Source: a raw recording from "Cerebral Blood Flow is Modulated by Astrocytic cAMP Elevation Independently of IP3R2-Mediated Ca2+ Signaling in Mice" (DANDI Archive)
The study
The authors ask whether a rise in astrocyte cAMP changes brain vessel diameter in mice, and whether calcium release through IP3R2 is needed. Many recordings use a light-driven cAMP-making enzyme (bPAC) in astrocytes; control mice, IP3R2 knockouts, startle and whisker stimulation serve as comparisons.

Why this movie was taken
It is one of several whisker-stimulation comparison recordings, not chosen for what it shows. A control-group C57BL/6j female, 12 weeks, under ketamine-xylazine, received 2 min of whisker stimulation; its start time is not stored. Somatosensory cortex is seen from above with a one-photon macroscope. Albumin-mScarlet labels blood plasma, so surface vessels are bright. Left: fluorescence. Right: smoothed change from the first 20 s (grey none, white brighter, black dimmer; -5% to +5%). Paired bright lines along both vessel walls mean widening, paired dark lines narrowing; one bright and one dark wall means movement. Slow, even vessel brightening can come from background bleaching. Clip 0 to 318 s, 160 frames about 2 s apart, each averaging 10 raw frames (5 Hz). Small sideways shifts and broad brightness changes were corrected. Scale not recorded; orientation may be rotated or mirrored.

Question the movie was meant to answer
Do surface vessels change in diameter or brightness during the recording with whisker stimulation, and if so which, when and in what direction?

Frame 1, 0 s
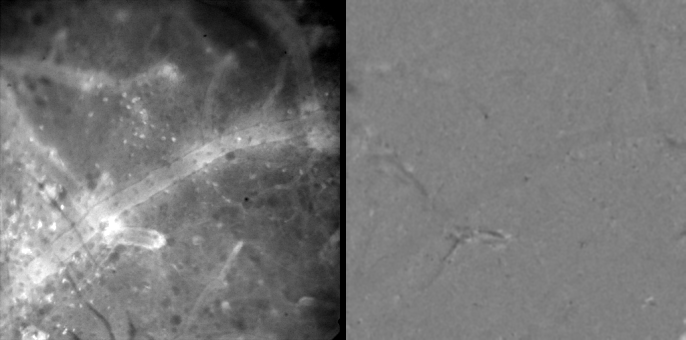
Pial vessels on the somatosensory cortex carry plasma labelled with albumin-mScarlet, so the signal marks the blood-filled lumen. A broad trunk crosses the field, joined by finer branches, and beside it a short, bright-rimmed vessel ends abruptly, probably where it turns down into the cortex. The oblique branch on the left lines up with the base of the short vessel across the trunk, so the two may be one vessel crossing it, but one frame cannot securely tell arteries from veins. The bright specks between vessels may be meningeal or perivascular cells that have taken up albumin, but this is a guess.

In arteries and arterioles, smooth muscle sets diameter. In other work, whisker-evoked activity relaxes it through neuronal, astrocytic and endothelial signals, and in awake mice the astrocytes add to dilation when stimulation is sustained [PMC9780254]. In spontaneously breathing mice under ketamine-xylazine, carbon dioxide rises and the response to paw stimulation is smaller and slower; pial arteries still dilated by 2 to 21%, and veins by less than 6% and later [PMC7317444]. Here, 2 min of whisker stimulation tests that response.

The network is near its baseline, with the trunk flat in the change map. Dark and bright lines are mixed within the oblique branch, the short vessel and a fine vessel leaving its base. Neither wall pair is uniformly dark, so this is better read as small movement or moment-to-moment flow than as narrowing. No response to stimulation can be inferred yet.

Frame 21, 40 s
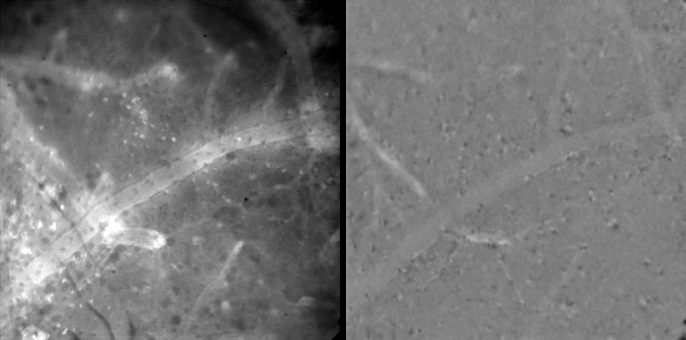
The oblique branch, the short vessel and the fine vessels at both its ends change together around 24 to 28 s, while the trunk barely does, which suggests that they form one tree crossing the trunk. The brightening runs from the oblique branch across the trunk into the short vessel, back along the fine vessel from its base, and out from its blunt end along a thin winding path. In the short vessel, however, the two bright lines are not its two walls: one lies at a wall and the other near the middle of the lumen, with dark stripes beside them. Its outer walls stay in place, and any widening at that moment is at most about 1 to 2%, close to the frame-to-frame scatter. A brief flow change, a pulse of pressure or a small sideways movement explains this at least as well as smooth-muscle relaxation. The swing does not last, and the unstored stimulus time prevents assigning it to the whiskers.

The oblique branch first shows one bright and one dark side, favouring movement, then a single bright band by 40 s, which could mean more labelled plasma but does not show widening. The trunk brightens faintly and evenly, clearly by 34 s, with no matched wall lines; background bleaching could explain this.

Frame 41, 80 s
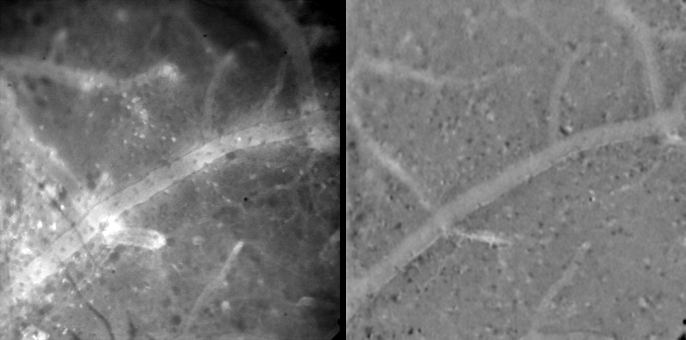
The venous-looking trunk and several of its tributaries gain labelled signal across their whole width from 40 to 80 s, slowly and in vessels that look unconnected, including the upper branches and the large one joining the trunk's far end. That fits the background bleaching faster than the plasma, though a small increase in plasma per unit of tissue cannot be excluded.

A sharper step is added at about 68 s. The oblique branch, which had weakened around 54 to 62 s, and the short vessel, uneven until then, both brighten within a few seconds and stay brighter to 80 s. At the same moment a thin bright line appears along the trunk's lower wall for most of its length, with no matching line on the upper wall, and other branches brighten too. A simultaneous change in so many vessels points to a slight tilt, focus shift or movement of the brain surface, perhaps with a common change in pressure or blood content, rather than to local smooth-muscle relaxation.

The short vessel gains its signal in the middle of the lumen while its outer walls stay where they were. Neither it nor the oblique branch shows a dilation that could be assigned to whisker stimulation.

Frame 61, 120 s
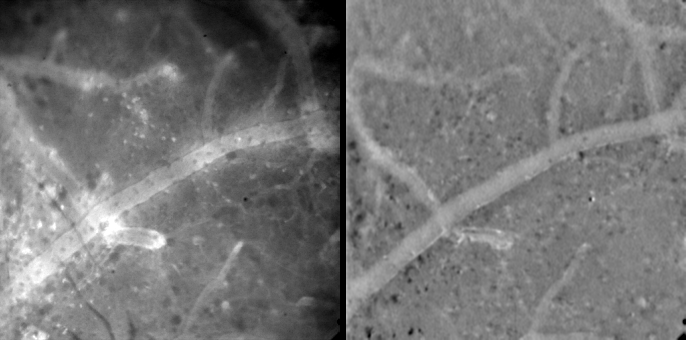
The short vessel does not widen; its labelled signal dips and then recovers. After holding its brightness to about 100 s it weakens through about 104 to 116 s, then brightens again at 118 to 120 s, when lines run along its length and around its blunt end. Only one of those lines lies near a wall. The other lies just past the middle of the lumen, and the outer walls have not moved, with width still within about 1% of its starting value. A changing stream of plasma and red cells, or a small focus shift, would give this pattern; relaxed smooth muscle should brighten both outer walls. The fine vessels at its ends brighten only weakly and do not strengthen with it.

The oblique left branch no longer falls back to baseline as it did around 54 to 62 s. Its brightest stretch shifts along its length, and the thin side branches below it, already faintly visible near 44 s, remain faint. This may reflect changing plasma content or flow as much as calibre. The trunk and upper tributaries still brighten evenly, so venous dilation remains unsupported; brief lengthwise streaks in the far tributary at 100 s could be plasma streaming.

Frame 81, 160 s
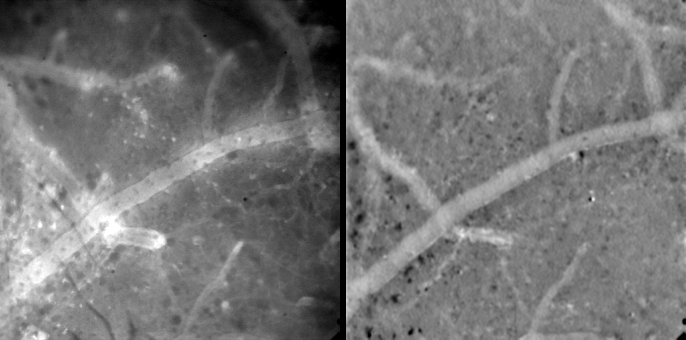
The short vessel keeps a fixed calibre while the labelled signal inside it keeps changing. Bright lines at 120 to 134 s, a patchier pattern at 140 s, a pair at 146 s and a fuller lumen by 154 to 160 s succeed one another, but by 146 s the paired lines sit inside the lumen, about halfway from the axis to the wall on one side and near the axis on the other. The pattern renews itself within about 4 s, which suits streams of plasma and red cells passing through, although small movement contributes. The overall brightening follows that of the trunk rather than exceeding it, so it needs no special dilation.

At 160 s two fine vessels also stand out, one running from its base beside the trunk and one descending near its blunt end. The first strengthens gradually from about 140 s. More plasma or flow in this path is possible, as is rising contrast while the background bleaches.

The oblique left branch keeps its raised signal, with a bright patch peaking around 146 s and no paired wall lines, so changing plasma content or flow is as likely as widening. The trunk stays evenly bright without matched edges, and lengthwise streaks recur in its far tributary, again suggesting plasma streaming. Venous dilation remains unsupported.

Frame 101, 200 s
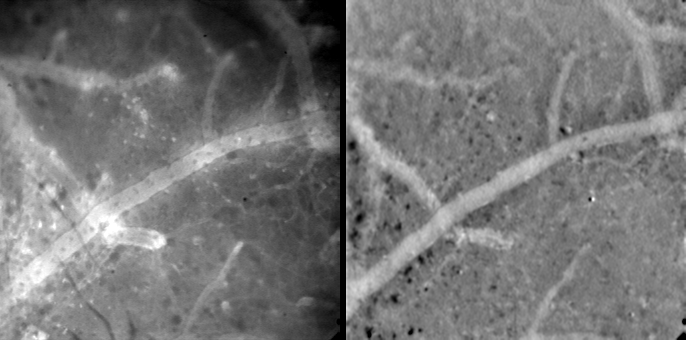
The short vessel neither widens nor regains tone in this interval: its calibre stays within about 1% of its starting value. Bright paired lines from 166 to 194 s lie mostly inside its lumen, and by 200 s they merge into a patchier band. The vessel's total labelled signal does not fall then, but edges up, so the change is a rearrangement of plasma and cells within the lumen, or a small focus change, rather than loss of width. A waning whisker response is therefore not shown.

The fine vessel descending near the blunt end fades by 194 to 200 s, whereas the one from the base dips only slightly. Another fine vessel, running along the trunk's lower side farther up, becomes visible from about 178 s and stays so to 200 s. Local flow could differ between these fine vessels, but small focus shifts and the falling background also change how well each is seen, so their visibility is weak evidence about smooth-muscle tone.

The oblique branch keeps its raised signal, with shifting bright patches and no paired walls. The trunk brightens slightly and evenly, so venous dilation remains unsupported.

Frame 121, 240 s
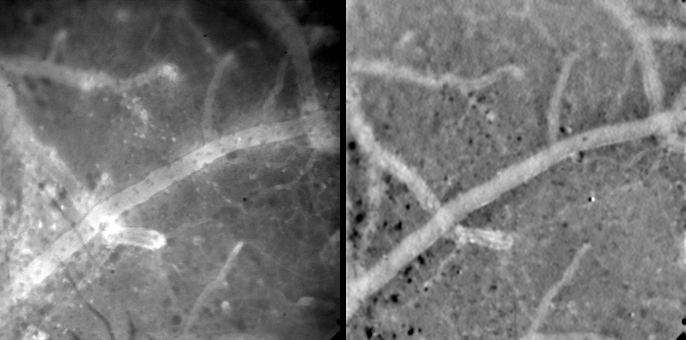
The short vessel and the oblique branch brighten together at about 230 to 234 s, again as if they share one blood path across the trunk, but neither visibly widens. The short vessel's signal had changed little from 200 to 228 s; it then steps up within a few seconds and stays up. The added signal fills the lumen, with lines near its axis and about halfway to the wall, while the outer walls stay in place. More labelled plasma per volume, through a change in haematocrit or flow, could do this, and so could a small focus shift. Relaxing smooth muscle would be expected to move the walls.

A side branch of the oblique vessel and the far end of the upper left branch brighten in the same step, the latter as a single band. Because these are not all one path, part of the step is probably shared by the whole field. The fine vessel from the short vessel's base strengthens gradually, and the one along the trunk's lower side farther up stays visible throughout.

The trunk adds only its slow, even brightening. A one-sided bright edge beside the short vessel, strongest around 214 to 230 s, favours movement; venous dilation remains unsupported.

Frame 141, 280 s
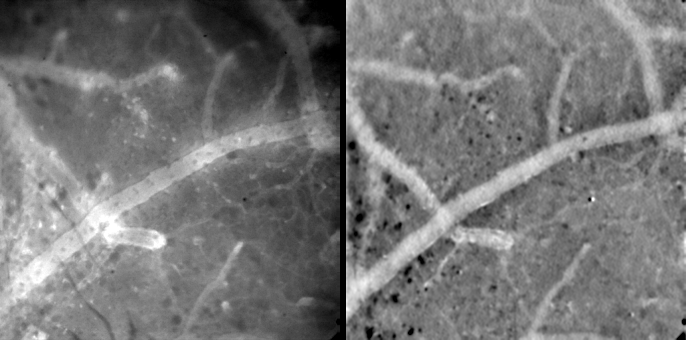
The short vessel keeps the brighter lumen it gained at about 230 s, and its calibre still does not change. The lines within it become patchier around 246 to 254 s, reappear by 266 s, merge at 274 s and rim the blunt end at 280 s, yet the total signal only wavers slightly and the outer walls hold their position. Shifting plasma and red-cell streams inside a vessel of constant tone, with small focus changes, account for this better than smooth muscle contracting and relaxing.

The fine vessel from its base stays clear, with small fluctuations and no lasting gain, and a thin path from the blunt end toward the fine branches below the trunk's far end can be followed. That layout supports a connected vessel path, but not a path that is relaxing together. A thin vessel near the upper branches also sharpens slowly, as expected if contrast rises everywhere while the background bleaches.

The oblique branch keeps its raised, shifting signal without paired walls, and the trunk stays evenly bright. A short one-sided bright edge on the trunk at 246 and 274 s favours movement; venous dilation remains unsupported.

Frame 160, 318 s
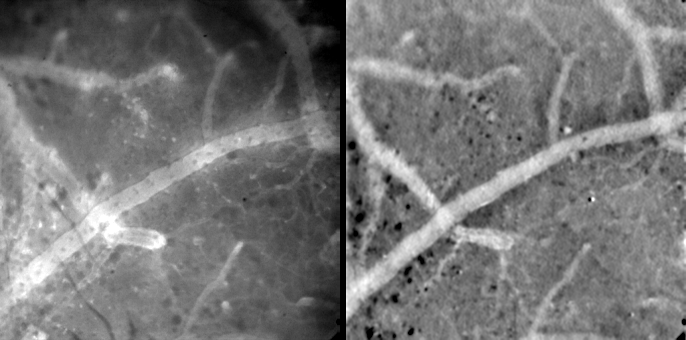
The short vessel ends the recording no wider than it began, so a sustained relaxation of its smooth muscle is not shown. Its width is about 2% below the starting value at the end, within what fading haze around it could produce. Its signal has risen most in the middle of the lumen, by about 3%, about half as much along its bright rims and hardly at all at the outer walls. Dilation would give the opposite order. Plasma brightening relative to bleaching tissue fits, and albumin fixed or taken up at the wall could be bleaching along with the tissue.

Its fine neighbours also remain. The one from its base dims briefly around 296 to 302 s and is clear again by 318 s, when the one descending near its blunt end shows small side branches. Local flow or focus could explain these flickers; they do not show separate changes of tone.

The oblique branch brightens in patches around 286 and 312 s, again without paired walls, so plasma content or flow remains as likely as widening. The trunk stays evenly bright and shows no clear venous dilation; bleaching background may explain that rise. Overall, no vessel shows a convincing whisker-evoked change in diameter, and the stimulus time needed to look for a small one is missing.

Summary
Pial arterioles set their diameter through smooth muscle tone. In other work, sensory stimulation under ketamine-xylazine widened pial arteries by 2 to 21%, and veins less and later [PMC7317444]. Albumin-mScarlet labels the plasma, so it reports lumen width and plasma content. Here the vessels brighten, but none convincingly widens. The short blunt-ended vessel keeps its calibre: its 20 s average widths stay between about 0.5% above and 2% below the starting value. Lines of changing signal run along it, but they are mostly inside the lumen rather than paired on its walls, and they rearrange within about 4 s, which suits moving plasma and red-cell streams plus small movement. Its overall brightening follows that of the venous-looking trunk. The oblique branch, the short vessel and the fine vessels at its ends swing together at 24 to 28 s and probably form one path crossing the trunk. Two later steps, at about 68 and 230 s, brighten the oblique branch and short vessel together; the first comes with a one-sided bright line along the trunk, favouring a tilt, focus shift or movement. The trunk and upper tributaries brighten slowly and across their whole width, consistent with background bleaching.

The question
The movie answers this partly. Brightness rises in most visible surface vessels, gradually from about 24 to 34 s to 318 s, by about 1 to 3%. The short vessel dips at about 104 to 116 s and steps up at about 68 and 230 s. No vessel shows a sustained pair of bright outer walls, so dilation is not shown, and none shows a pair of dark walls. In the short vessel, a steady widening of about 2% or more should have been detectable; the oblique branch has one wall lost in bright tissue, so its calibre cannot be judged. The trunk's one-sided bright edges favour movement. Without the stimulus time or an unstimulated recording, a small or brief whisker response cannot be excluded, and none of the steps can be assigned to the whiskers.

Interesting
First, many bright specks between vessels dim steadily from the first 20 to 30 s, those between the branches by about 1 to 4% by 318 s, as vessels brighten. They may be cells holding trapped albumin that bleaches while circulating plasma is replenished. I am moderately confident in bleaching, less in cell identity. Varying light dose and staining for macrophages would test each.

Second, the short vessel has a bright rim and dimmer core from the start, and the core gains about 3% while the rims gain about half that. Albumin held in or around the wall would bleach, whereas plasma in the core is renewed; a changing red-cell column is an alternative. My confidence is low to moderate. Two-photon cross-sections with labelled red cells, and a bleach-recovery test on the rim, would separate them.

Third, the swing at 24 to 28 s runs through the oblique branch, across the trunk and into the short vessel and its fine neighbours, while the trunk hardly changes. A pressure or flow change in one arteriolar tree could do this, but movement confined to that tree is a strong alternative, so confidence is low. Line-scan flow measurement with timed whisker trials and smooth-muscle calcium would test it.

